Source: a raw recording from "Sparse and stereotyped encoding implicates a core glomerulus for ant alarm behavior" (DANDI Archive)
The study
The authors image odour-evoked calcium responses in the antennal lobe, the brain's first smell centre, of living clonal raider ants (Ooceraea biroi). They ask how alarm pheromones are represented across its glomeruli and how alike this is between individuals. Ants received alarm pheromones, general odorants or paraffin oil (negative control).

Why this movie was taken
It is one recording of many, from the general odorant set, and was not chosen for what it shows. A 60-day-old female worker (line B; ObirOrco-QF2, 15xQUAS-GCaMP6s, ie1-DsRed) received 48% isopropanol from 2.3 to 7.3 s. GCaMP6s in olfactory sensory neuron axons brightens as calcium rises. Right antennal lobe; up is lateral, right is anterior, though the picture may be rotated or mirrored. Two-photon, 40 volumes about 1.2 s apart, 0 to 47.18 s; 0.385 µm per pixel. Left: fluorescence, dim planes brightened. Right: largest dF/F among planes against the first two volumes, black 0% or less to white +150%; falls are not shown. Both project 8 of 33 planes (35-140 µm deep, 15 µm apart), so depth is lost and planes between are missing. Sideways movement was corrected; movement or depth drift can still cause speckle, patches or bright edges. Bleaching was not corrected.

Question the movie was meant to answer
Does fluorescence in the antennal lobe change around the isopropanol stimulus, and if so where, when and for how long?

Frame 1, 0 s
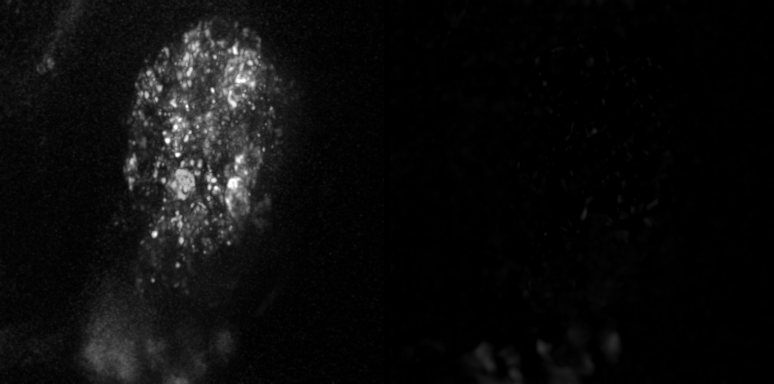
The right antennal lobe is at rest, receiving the sensory axons that bring smell information from the antenna. Each olfactory sensory neuron typically expresses one odorant receptor, which works with the co-receptor Orco as an odour-gated cation channel. In ants, axons sharing a receptor generally converge on the same glomerulus, a ball of neuropil where they synapse onto projection neurons and local interneurons. Clonal raider ants have roughly 500 glomeruli, so an odour can be encoded by which ones become active. Here Orco-driven GCaMP6s reports calcium only in the sensory axons, so the movie shows the lobe's input, not its output.

The resting fluorescence outlines a densely innervated oval lobe, its axons gathered into bright clumps and at least one distinct round glomerulus. This brightness reflects indicator amount and axon density as well as resting calcium, so bright clumps need not be active. The dF/F map is almost dark, as expected because this volume is part of its own baseline. The weak patches beyond the lobe's presumed medial end lie in hazy tissue and probably reflect movement.

At 2.3 s, isopropanol will test which sensory inputs respond, how strongly and for how long.

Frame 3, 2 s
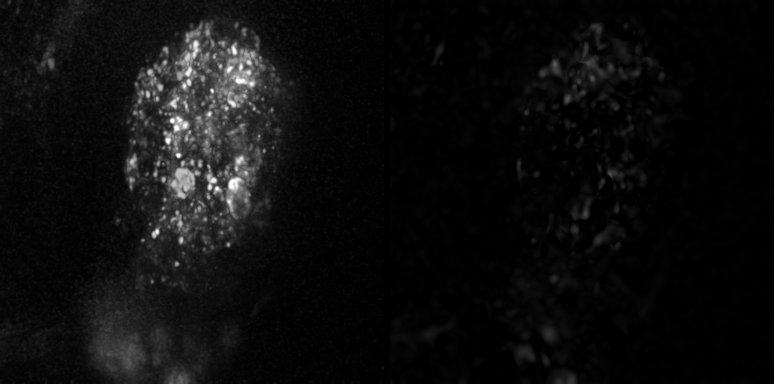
The sensory axons show no convincing odour response yet. At 1.2 s per volume, this is the third one, taken at about 2.4 s, just as isopropanol is switched on. Vapour must still reach the antenna, open receptor-Orco channels and trigger spikes that admit calcium at the axon terminals, so at most the very start of a response could be caught here.

Weak dF/F has appeared across the lobe, mostly toward its lateral end and in a few spots nearer the medial end. It forms thin crescents and fragments rather than filling whole glomeruli, and similar patches lie outside the lobe. The distinct round glomerulus does not fill in, while neighbouring clumps change slightly in shape and sharpness. This fits a small tissue movement, perhaps in depth, better than receptor-specific input. It is also the first volume outside the baseline, so some extra speckle is expected. A real response should brighten the same glomeruli over the next volumes.

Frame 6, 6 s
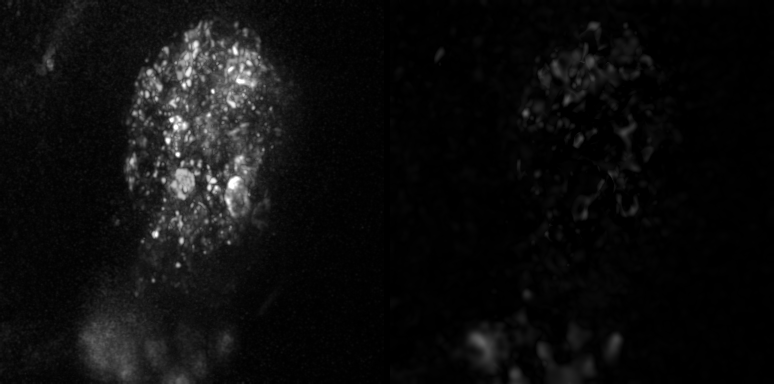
A small group of sensory terminals on the posterior edge gives the first plausible isopropanol response, nearly 4 s into the odour. One compact spot there has risen from about 13% dF/F at odour onset to 21% near 5 s and 36% now, filling in without changing place. The posterolateral clump has begun to fill too. Calcium would build like this if receptors were opened as the vapour reached the antenna; in another recording from this ant, 3-hexanone input also starts at about 5 s. A local change in depth is still possible.

Other changes fit movement better. A small area just medial to the round glomerulus was faintly raised at onset, strengthened near 4 s, then faded to a partial ring while isopropanol was still on. The large anterior clump gains only a U-shaped rim as its outline changes, and the rest of the lateral dF/F remains fragmented. The hazy tissue beyond the medial end brightens in blurred patches that shift. Suppression would be invisible in this map.

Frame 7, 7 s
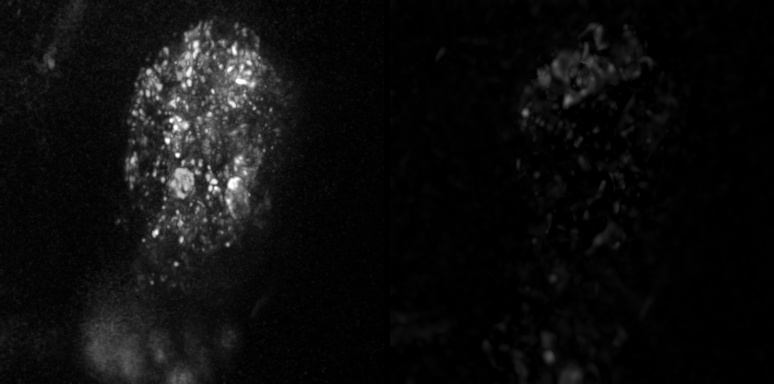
Sensory terminals along the posterolateral margin keep brightening as the odour ends, and are now the best candidate for an isopropanol response. The posterior-edge spot reaches about 44% dF/F, a fainter punctum just medial to it begins to rise, and part of the posterolateral clump fills to about 34%. They brighten in place, as expected if calcium builds up in terminals during the stimulus, though a local depth change is not excluded.

The wider lateral cluster is less certain. Its scattered fragments have merged into broader, partly filled patches that could be several neighbouring glomeruli, but fragments were already there at odour onset and some patches are still curved edges, so movement remains a strong alternative.

Movement is clearly contributing elsewhere. The partial ring medial to the round glomerulus and the U-shaped rim have faded before the odour ended, and a faint, irregular patch medial to the large anterior clump has returned after fading at 5 to 6 s. The bright patches beyond the medial end have also largely faded. The round glomerulus still shows no filled rise.

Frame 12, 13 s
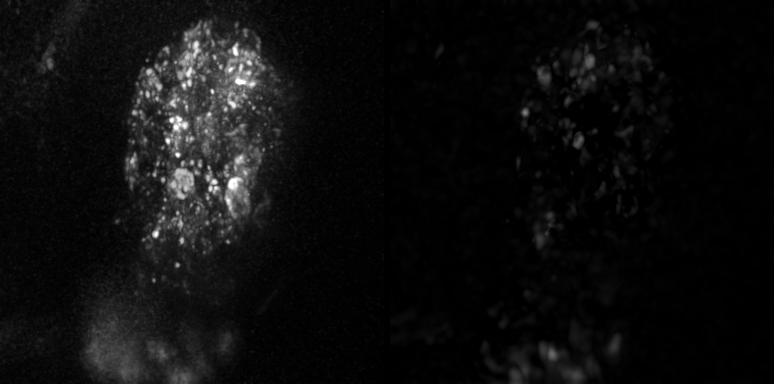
Small groups of sensory terminals at the posterolateral margin peak just after isopropanol ends and keep raised calcium through 13 s. The posterior-edge spot peaks near 53% dF/F at about 8.5 s and then holds near 45%; the filled spot in the posterolateral clump peaks at a similar level and eases to about 33%; the punctum beside the edge spot peaks near 18%. Neighbouring puncta stay aligned, so gross displacement does not explain these rises. In a second isopropanol recording from this ant, the posterior-edge pair rises again at a similar time, which favours odour-linked input over chance drift. An odour-triggered movement or a response to the air pulse could also repeat. Outlasting the stimulus is not unusual, since 3-hexanone input in this ant peaks near 11 s in another recording.

The broad lateral cluster is less convincing: it weakened just after offset, returned at about 11 s with nearly the same curved bands, then broke up, as tissue moving in and out of position would. A third spot, lateral to the round glomerulus, grew mainly between 10 and 12 s; drift, spontaneous activity or an off-response could explain it. The round glomerulus still does not fill in.

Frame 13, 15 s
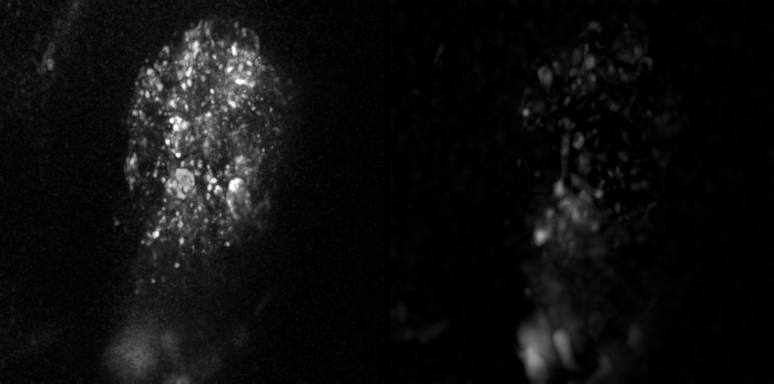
The brain has probably shifted or tilted, carrying the medial lobe into a different position or depth. At about 15 s, nearly 8 s after isopropanol ended, dF/F rises together in a posteromedial clump, in the neuropil just medial to the round glomerulus and in the haze beyond the lobe. The haze itself changes shape and moves anteriorly by roughly 8 µm, while the large anterior clump narrows and medial puncta look different. Calcium entry brightens terminals but should not reshape tissue. Muscle contraction or gut movement could displace the brain, though neither is visible here.

The posteromedial clump is the most compact rise and was already faintly raised at 13 s, so some sensory activity there cannot be excluded. The round glomerulus gains a spot along its posterior edge rather than filling in. The candidate terminals at the posterolateral margin barely change: the posterolateral spot stays filled near 34% and the posterior-edge spot near 40%, so lingering odour-driven calcium remains possible there.

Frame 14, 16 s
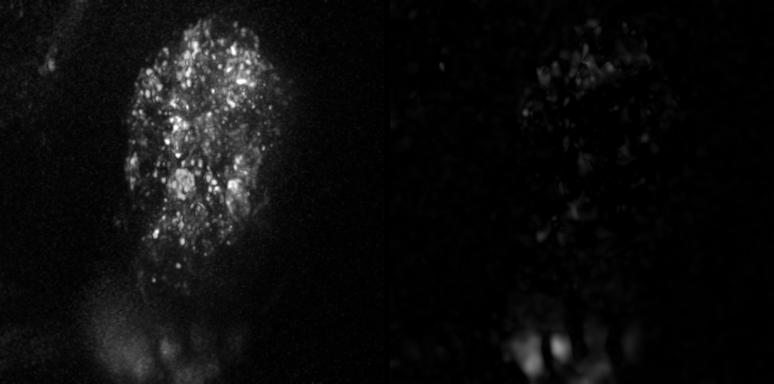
The medial lobe has probably moved again, into another displaced position, ending the rise seen at 15 s. Within a single volume, dF/F collapses together in the posteromedial clump, the neuropil medial to the round glomerulus and the tissue leading toward the haze, leaving faint remnants. The large anterior clump narrows further instead of recovering, and the puncta at the medial end change. GCaMP6s can lose much of a weak signal in about a second, so a brief burst in the posteromedial terminals is not excluded. However, a shared fall accompanied by reshaping fits displacement better than separate receptor channels switching off together. The haze beyond the lobe has moved about halfway back but stays raised.

The candidate odour response weakens in the same volume: the posterior-edge spot drops from about 40% to 23% and the posterolateral spot from 34% to 20%. Calcium clearing more than 8 s after isopropanol ended could do this, but the spot lateral to the round glomerulus also vanishes at once, so displacement probably contributes. The round glomerulus still shows no filled rise.

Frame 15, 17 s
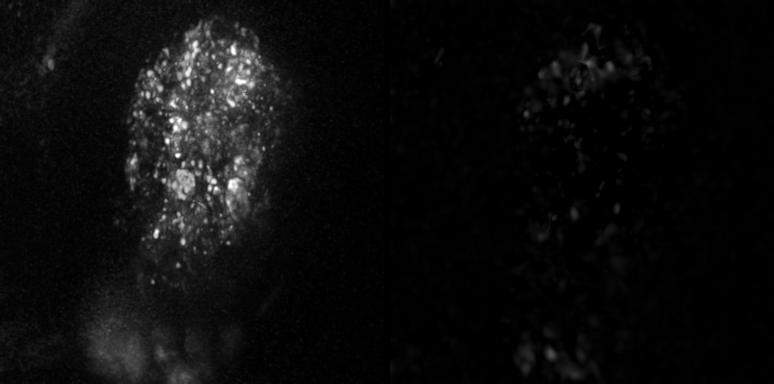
The tissue beyond the lobe has now moved most of the way back from the displacement that peaked around 15 s, but the medial lobe has not followed, and its large anterior clump is still narrow. The blurred patches beyond the lobe drop sharply in dF/F and change shape again between volumes, as expected if the tissue is settling rather than if separate axon populations are losing calcium.

Within the lobe, the diffuse patch medial to the round glomerulus has given way to a small filled oval, and another has appeared beside the large anterior clump. Both are compact enough to be small glomeruli or clusters of axon terminals, so brief spontaneous calcium entry is possible. However, they are weak, seen in one volume, and arise where bright puncta have just moved, so misalignment is likelier.

At the posterolateral margin, the candidate response has mostly faded nearly 10 s after isopropanol ended: the posterolateral spot is near 10%, the punctum beside the posterior-edge spot is close to baseline, and the edge spot holds about 20%. The wider lateral patches strengthen slightly again, mixed with curved edges, which weakens an odour explanation for them. The round glomerulus still does not fill in.

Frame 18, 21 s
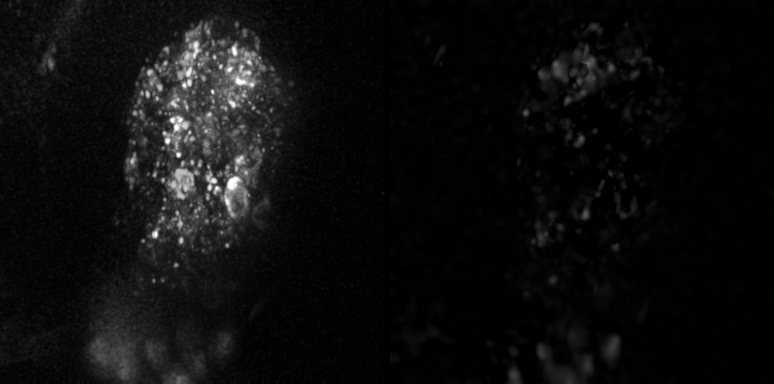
The brain is probably rocking between two positions rather than settling, as I suggested at 17 s. The tissue beyond the lobe takes one shape at 17 and 19 s and another at 18 and 21 s, and parts of the medial lobe alternate with it. The oval medial to the round glomerulus becomes a curved edge and back again, a ring lateral to that glomerulus fades and returns, and the U-shaped rim around the large anterior clump reappears. Receptor-specific input should not switch like this in step with non-glomerular tissue.

The lateral cluster behaves differently. It dips at 18 s, then strengthens through 19 and 21 s into broader, smoother patches in both positions, so rocking alone does not explain it. The small spot on the posterior edge also persists. Slow depth drift is likeliest, because this rise comes 12 to 14 s after isopropanol ended, though spontaneous or delayed sensory activity remains possible. The round glomerulus still does not fill in.

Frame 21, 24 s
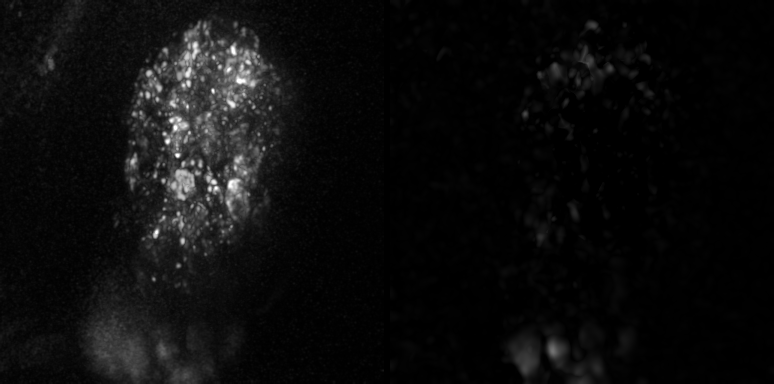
The brain has moved again, and no sensory axon population begins a new sustained rise nearly 17 s after isopropanol ended. The medial lobe and the tissue beyond it held nearly the same position from 21 to 22 s, then changed together: the U-shaped rim and the patch medial to the round glomerulus strengthened at 22 s and vanished at 23 s. The blurred tissue took one shape at 23 s and another at 24 s, so my two-position rocking was too simple; movement is irregular.

The lateral cluster weakened sharply by 22 s, before this medial shift, and stayed patchier. Calcium clearance after spontaneous firing could do this, but so could a local depth change. The posterior-edge spot persists at about 25%, roughly half its early peak; slow calcium clearance or a lasting small offset in depth could hold it there.

Most of the medial lobe is now dark in dF/F although the large anterior clump is narrower, so darkness need not mean a return to baseline. The round glomerulus remains unfilled.

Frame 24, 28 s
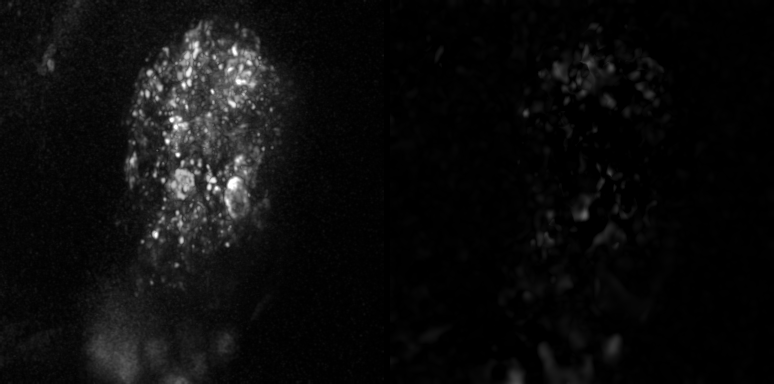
The medial lobe has probably been displaced again, after a quieter stretch in which its sensory axons changed little. From 24 to 27 s a small oval medial to the round glomerulus held nearly steady, while the tissue beyond the lobe kept changing shape. So that tissue can move without much effect on the lobe.

At 28 s, within one volume, the oval gives way to a larger, partly filled patch. An irregular patch appears medial to the large anterior clump, along with fragments around the puncta between that clump and the round glomerulus. The clump itself broadens and the blurred tissue rearranges. A spontaneous burst in a few receptor channels could raise calcium this fast, but similar patches accompanied earlier displacements, so movement is likelier.

The lateral cluster stays weak and patchy, for which slow drift remains the best explanation. The posterior-edge spot holds near 20 to 25%, well below its early peak, so residual calcium and a lasting depth offset are both possible. Nearly 21 s after isopropanol ended, none of the new changes looks odour-locked, and the round glomerulus remains unfilled.

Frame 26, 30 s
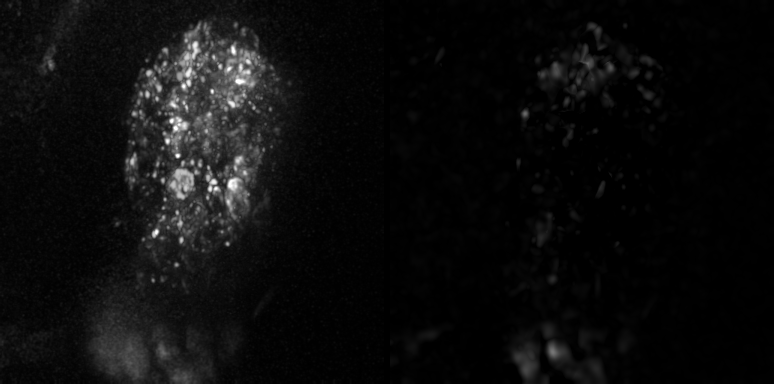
The medial lobe has probably moved back in two steps, so the 28 s rise looks like another passing displacement. At 29 s, the patch medial to the round glomerulus shrinks to fragments and the one medial to the large anterior clump dims, while the clump and the blurred tissue beyond the lobe barely change. That graded fade alone could be calcium clearing from axon terminals. By 30 s, however, both patches are gone, the clump is narrower, and the blurred tissue has rearranged with a new raised patch, a combination that movement explains better. A weak elongated patch remains in the posteromedial clump, its shape changed.

The lateral cluster becomes slightly broader and smoother through both volumes, and the posterior-edge spot strengthens a little. Because they rise while the medial patches fall, they are not simply following the medial shift; local depth drift or weak spontaneous input could contribute. Nearly 23 s after isopropanol ended, an odour response is unlikely. The round glomerulus remains unfilled.

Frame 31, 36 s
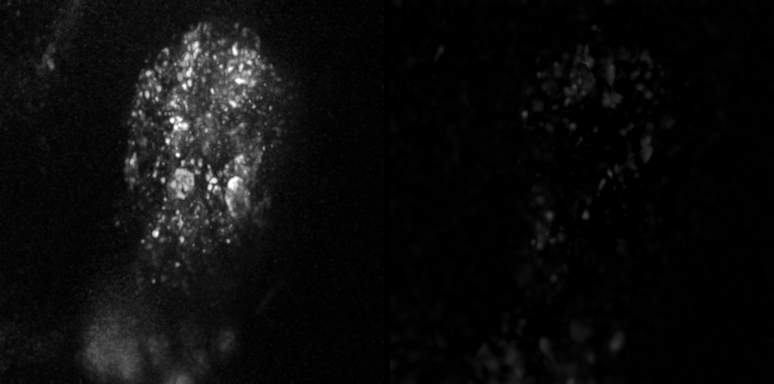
The lateral sensory axons lose about a third to a half of their broad dF/F rise, and no population starts a new sustained increase nearly 29 s after isopropanol ended. The lateral cluster breaks up unevenly: one patch recovers briefly at 34 s before fading, leaving weaker, differently placed fragments by 36 s. Calcium clearing after spontaneous firing could contribute, but slow drift in depth still explains the rearrangement better. The posterior-edge spot eases back to about 20%.

The elongated patch in the posteromedial clump strengthens at 31 to 33 s, then dims and divides into small spots. Weak, brief input to a few terminals is possible, but nearby bright puncta could produce this if slightly displaced. Meanwhile, the tissue beyond the lobe keeps changing shape between volumes, so movement continues.

At 36 s, a compact patch appears on the anterior edge, lateral to the large anterior clump. It could be a spontaneously active glomerulus, but one volume cannot separate this from movement. The round glomerulus remains unfilled.

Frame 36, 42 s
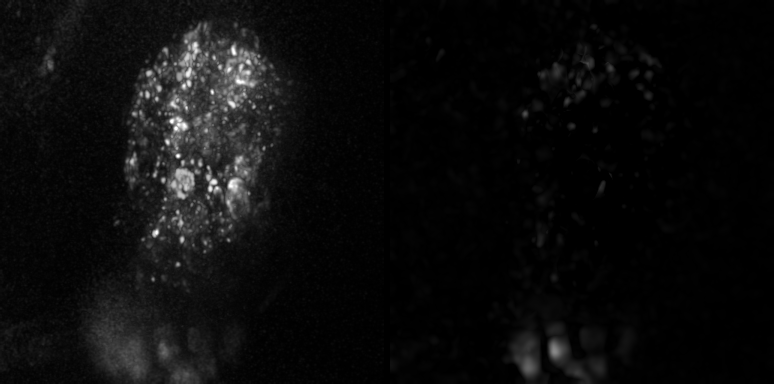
The medial lobe is now rocking almost rhythmically, while the sensory axons stay quiet about 35 s after isopropanol ended. Its puncta take one arrangement at 38, 40 and 42 s and another at 39 and 41 s. A small spot between the round glomerulus and the large anterior clump appears only in the second, so it is probably a displaced terminal rather than a firing one. The tissue beyond the lobe does not keep a simple two-state beat: its dF/F is strong at 38 and 42 s but weak from 39 to 41 s. At 24 s I called two-position rocking too simple, but it does describe the lobe in this stretch. Pumping muscles or gut could drive it, and sampling every 1.2 s could disguise a faster rhythm.

The anterior-edge patch seen at 36 s is gone by 38 s and does not return, so it gives no evidence of sustained input. The posteromedial patch fades further; drift, bleaching or calcium clearance could each contribute. Weak lateral fragments and the posterior-edge spot persist, and the round glomerulus remains unfilled.

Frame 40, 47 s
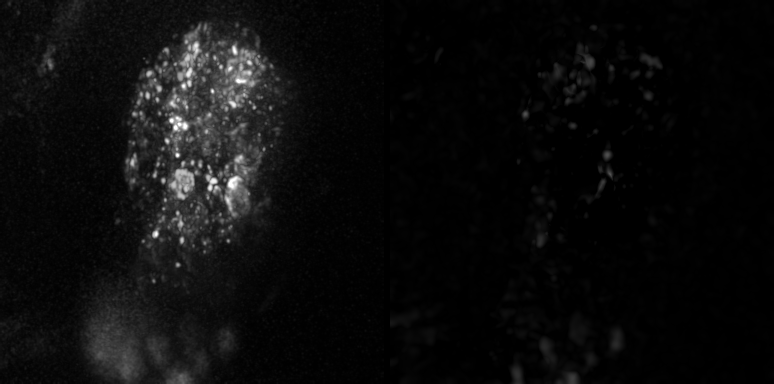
The sensory axons end the recording quiet, 40 s after the odour stopped. The tissue beyond the lobe now alternates, with one shape at 44 and 46 s and another at 45 and 47 s, though its dF/F stays well below the 42 s level. The posteromedial patch brightens slightly in the second position, so it partly follows that motion.

The puncta between the round glomerulus and the large anterior clump gain several thin slivers of dF/F through both positions. Slow displacement of bright terminals is likelier than firing; the round spot just lateral to them appears only in the last volume and cannot be tested. Weak lateral fragments and the posterior-edge spot persist, the spot at about half its early peak.

Across the movie, the best odour-locked change was a small one: terminals on the posterior edge and in the posterolateral clump brightened during isopropanol, peaked about 1 s after it ended and had mostly faded by 17 s. Input elsewhere was not convincing. Sparse input suits her age, since isopropanol drives broad lobe responses in young but not 60-day-old ants (PMC11265976). Suppressed or unsampled responses remain possible.

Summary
Olfactory sensory neurons carry odour information from the antenna into the antennal lobe, where axons sharing a receptor generally converge on one glomerulus. An odour-gated receptor-Orco channel triggers spikes, and calcium enters the terminals, brightening GCaMP6s. A clear response should therefore fill particular glomeruli after odour onset, then decay.

Only a few small groups of terminals came close to this pattern. A compact spot on the posterior edge brightened from about 13% dF/F at odour onset to 53% at 8.5 s, with a fainter punctum beside it and part of the posterolateral clump rising alongside. They stayed raised until about 15 s and had mostly faded by 17 s, although the edge spot kept about half its peak. The rest of the lateral cluster came and went, at 7, 11, 19 to 21 and 29 to 30 s. The medial lobe and the tissue beyond it changed together at 15 s; the tissue was nearly back by 17 s and the lobe by 18 s, most likely a displacement. Further shifts followed, including one at 28 to 30 s. Late in the recording, the lobe and then the tissue beyond it rocked between positions.

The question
Yes, probably, but only locally. The best candidates are the posterior-edge terminals and a spot in the posterolateral clump, which rose from about 5 to 6 s, peaked at about 8.5 s and largely declined between 15 and 17 s. They brightened in place while neighbouring puncta stayed aligned, and the posterior-edge pair rose again in a second isopropanol recording from this ant. Two cautions remain: part of the fall at 16 s coincides with tissue displacement, and a local depth change, odour-triggered movement or air-flow response could also repeat. The weak fragments at 2.4 s are not a response, because the other recordings examined show the same step when the baseline ends. Strong or widespread input is unlikely in the planes shown, although 3-hexanone drove broad input in this ant, so the preparation could respond. In related work, isopropanol responses across the lobe were more than 57-fold weaker in 60-day-old than in young ants (PMC11265976). This map cannot show suppression. Paraffin oil controls and all planes are needed.

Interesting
1. The posterior-edge terminals rise slowly and outlast the odour by several seconds. Slow vapour clearance, prolonged receptor firing or slow calcium removal could explain this. I am fairly confident of the rise, less so that isopropanol itself causes it. Interleaved paraffin oil, a dilution series and a calcium-insensitive red protein in the same axons would test it.

2. The medial lobe rocks between two positions from 38 to 42 s, and the tissue beyond it alternates between two shapes at 17 to 21 s and 44 to 47 s. Pumping muscle or gut could be pushing them. I am fairly confident of the movement, but not of its source or true rhythm, because slow sampling could disguise a faster one. Fast single-plane imaging with simultaneous video of the mouthparts and body would test this.

3. The round glomerulus is bright at rest yet never fills in. It may have dense axons, more indicator or higher resting calcium, with receptors insensitive to isopropanol. Its lack of a visible rise is fairly certain; the cause is unknown. An odour panel, axon labelling and calcium-saturated calibration could distinguish these.

